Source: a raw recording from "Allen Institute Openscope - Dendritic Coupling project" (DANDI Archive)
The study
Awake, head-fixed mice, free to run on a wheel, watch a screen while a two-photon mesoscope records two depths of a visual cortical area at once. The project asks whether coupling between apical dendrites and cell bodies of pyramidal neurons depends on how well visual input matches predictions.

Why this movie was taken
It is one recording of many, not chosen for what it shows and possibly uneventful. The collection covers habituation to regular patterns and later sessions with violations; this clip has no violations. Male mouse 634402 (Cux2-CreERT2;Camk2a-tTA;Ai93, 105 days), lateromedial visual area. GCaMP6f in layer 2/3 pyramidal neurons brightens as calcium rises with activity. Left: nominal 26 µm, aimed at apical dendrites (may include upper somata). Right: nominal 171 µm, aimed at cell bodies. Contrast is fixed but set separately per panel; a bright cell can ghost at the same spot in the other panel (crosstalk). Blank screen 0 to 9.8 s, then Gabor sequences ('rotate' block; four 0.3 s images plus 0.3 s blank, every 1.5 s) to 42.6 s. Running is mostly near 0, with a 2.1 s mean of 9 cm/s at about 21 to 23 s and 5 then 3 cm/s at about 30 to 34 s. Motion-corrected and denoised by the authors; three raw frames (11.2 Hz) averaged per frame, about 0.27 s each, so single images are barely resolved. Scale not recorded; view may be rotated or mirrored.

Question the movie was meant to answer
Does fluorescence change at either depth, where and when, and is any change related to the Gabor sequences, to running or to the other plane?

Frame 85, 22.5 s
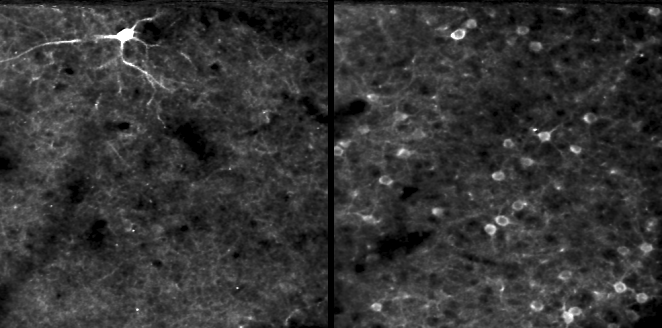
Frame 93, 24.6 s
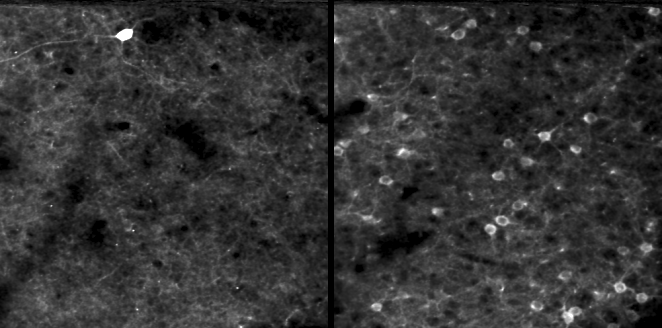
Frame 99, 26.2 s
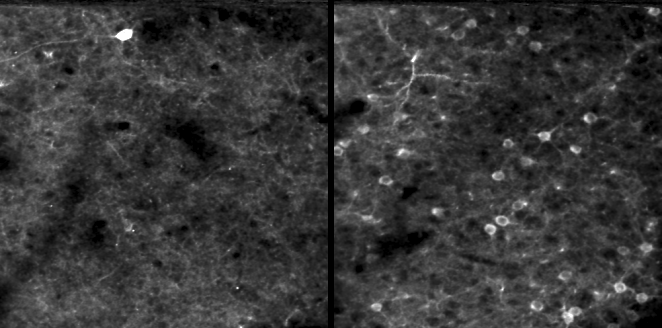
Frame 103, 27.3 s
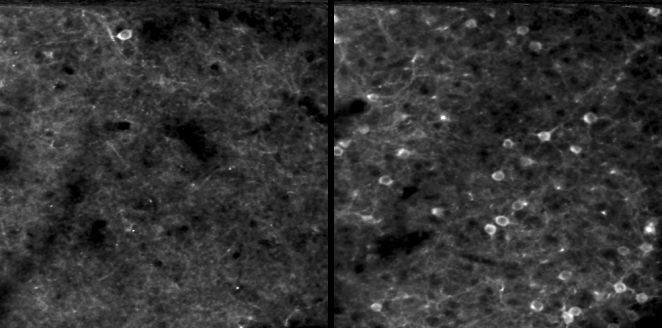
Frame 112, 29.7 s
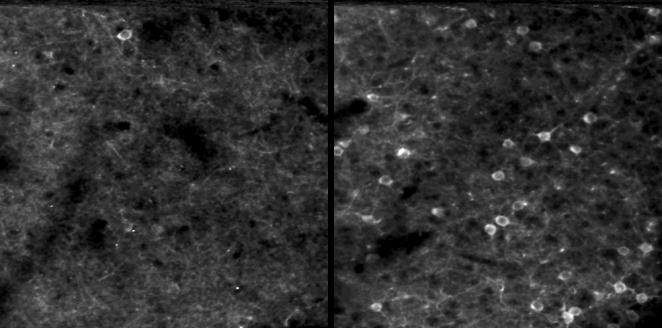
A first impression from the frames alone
The soma re-brightens at 26.2 s with almost no dendritic signal. Seen: at 1.9 s this soma still has a dark centre, yet its long and branching dendrites already stand out. At 25.4 s it is again a ring, and at 26.2 s it fills while the dendrites barely change. So a bright soma and visible dendrites come apart in the same cell and plane. Known: dendritic invasion by backpropagating spikes varies with firing pattern and inhibition. Inference: this late firing may invade the dendrites poorly, perhaps because of inhibition or channel inactivation after the burst. Residual somatic calcium and display saturation could exaggerate the contrast.

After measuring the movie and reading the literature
Small soma flash barely reaches the dendrites
One nerve cell's body lit up again about two seconds after a strong burst while its branches hardly changed, and other cells in these movies do the same in most of their small events, so this looks like a common feature of weak events and not a special effect of the burst.

What cannot be tested comes first: spike number, inhibition and channel state are not recorded, this is one event in one cell, and raw unclipped data at native rate were not available.

The observation holds. A shallow neuron fires two large bursts, near 2 s and 22 s, that light its soma and every visible branch. As the second fades the soma brightens again, peaking at 26.2 s, while the branches hardly move. The unsaturated soma rim rises by 557 units, against 439 and 619 in the first frames of the bursts. The mean of six branches rises at most 0.013 of its burst level, within the quiet range, against 0.273 and 0.297. Shift is 0.1 px or less and the brightening is soma-shaped. A dendritic part of a few percent is not excluded.

The comparison with 1.9 s is not between like events. Simulation with the movie's 3-frame averaging shows that a fast dendrite leads a slow soma 1.8- to 4.6-fold at a burst's leading edge, so averaging and kinetics could produce the dendrites seen beside a dark-centred soma. They could not produce the late event: the same simulation gives small events a ratio above 1. The ghost puts this event at about 4-6% of burst level, and a model fitted to either burst predicts a dendritic rise of 0.046-0.054, about four times what is seen, though within the model's error. Denoising could also hide faint dendrites, and this is untested.

Is it special to the moment after a burst? Probably not. In 10 hand-picked cells from 4 movies, 16 of 22 small somatic events have weak dendrites, in 8 of 8 cells with small events. Weak ones make up 3 of 7 soon after strong dendritic activity, 7 of 8 long after, and 4 of 5 with none before. Against a simple size rule, 6 of 22 small events are not weak and 4 of 19 large ones are; somatic clipping also lowers the ratios of small events.

My inference is a weak somatic event, perhaps few or low-frequency spikes, with a disproportionately small dendritic signal. That part of the first reader's idea, weak dendritic representation, is partly supported; burst-related inhibition or inactivation is not.

No paper on this dataset was found. The nearest known work, in layer 5 of mouse V1, reports that about 40% of somatic events, mainly small, fade toward the tuft, and shows soma events absent from the trunk. What remains new is only a layer 2/3, LM example close to the soma.

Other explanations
1. Inhibition or channel inactivation after the burst (first reader). Test run: if recency mattered, weak events should cluster soon after strong dendritic activity. They do not: small events are weak in 3 of 7 within 10 frames, 2 of 2 at 11-25, 7 of 8 later than 26, and 4 of 5 with no earlier strong event in the clip. Small counts, 4 of the 7 recent ones from one cell. About 0.05-0.1 as a specific cause here; inhibition itself is untestable.
2. Failure of backpropagation along the tree. Against: the trunk about 20 px from the soma is as weak as far branches. About 0.1; low-frequency attenuation overlaps with the main explanation.
3. Display clipping. Rim, nucleus and ghost rise without needing clipped pixels in this event: about 0.02 here. In the other cells it does inflate the counts.
4. Authors' denoising suppressing faint dendrites, or demixing altering the ghost: not testable without raw data; about 0.1.
5. Focal shift: late profile is broader at 6 px (251 against 72-147 in decays), against which shift 0.1 px or less and correlation about 0.94. About 0.03.
6. Crosstalk from the deep plane: right panel is far dimmer there and follows the left cell. About 0.01.
7. Indicator nonlinearity on residual somatic calcium: probably contributes to this event; size not measured.

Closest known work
PMC6974354 (opened, passages read), Francioni et al. 2019, is the nearest: in awake mouse V1 layer 5 neurons about 40% of somatic events attenuate from soma to tuft, mostly small ones; Video 1 shows events in a soma and not its trunk; low-frequency backpropagating spikes are the suggested cause. Same: small somatic events without dendritic ones, large ones mostly coupled. Differs: layer 5, GCaMP6s, compartments 170 um apart. Left as new: only an example in layer 2/3, LM, GCaMP6f, in one plane and close to the soma.
PMC6821494 (opened, passages), Kerlin et al. 2019: L2/3 soma and dendrites together; most dendritic transients coincide with global events; measures dendritic independence.
PMC6664352 (opened, passages), review: somatic calcium decays more slowly than in the proximal dendrite; in one L2/3 study dendritic signal was linear in spike number, which does not favour a supralinear reading.
PMC12929537 (opened, passages): human L2/3 slices, dendritic profile. PMC6740370 (Waters et al. 2003): not available, title only.

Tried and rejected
Mean soma intensity: clipped. Model without a lead term: under-predicts onsets about two-fold, replaced. Soma edge and halo: few or contaminated pixels, not linear with the ghost. First event detector: it missed both bursts of this cell, so its history labels were discarded; the second recovers both (frames 12 and 86). Kinetics as the full cause of the late event: rejected by the simulation. Nucleus-only event: ghost increment is centre-weighted (140 against 83), but noise is 16-18 per value and the ring was decaying, so not claimed. Gabor link: frame 99 is at 1.43 s of the 1.5 s cycle, one event, no inference. Native-rate and unclipped dF/F could not be tested.

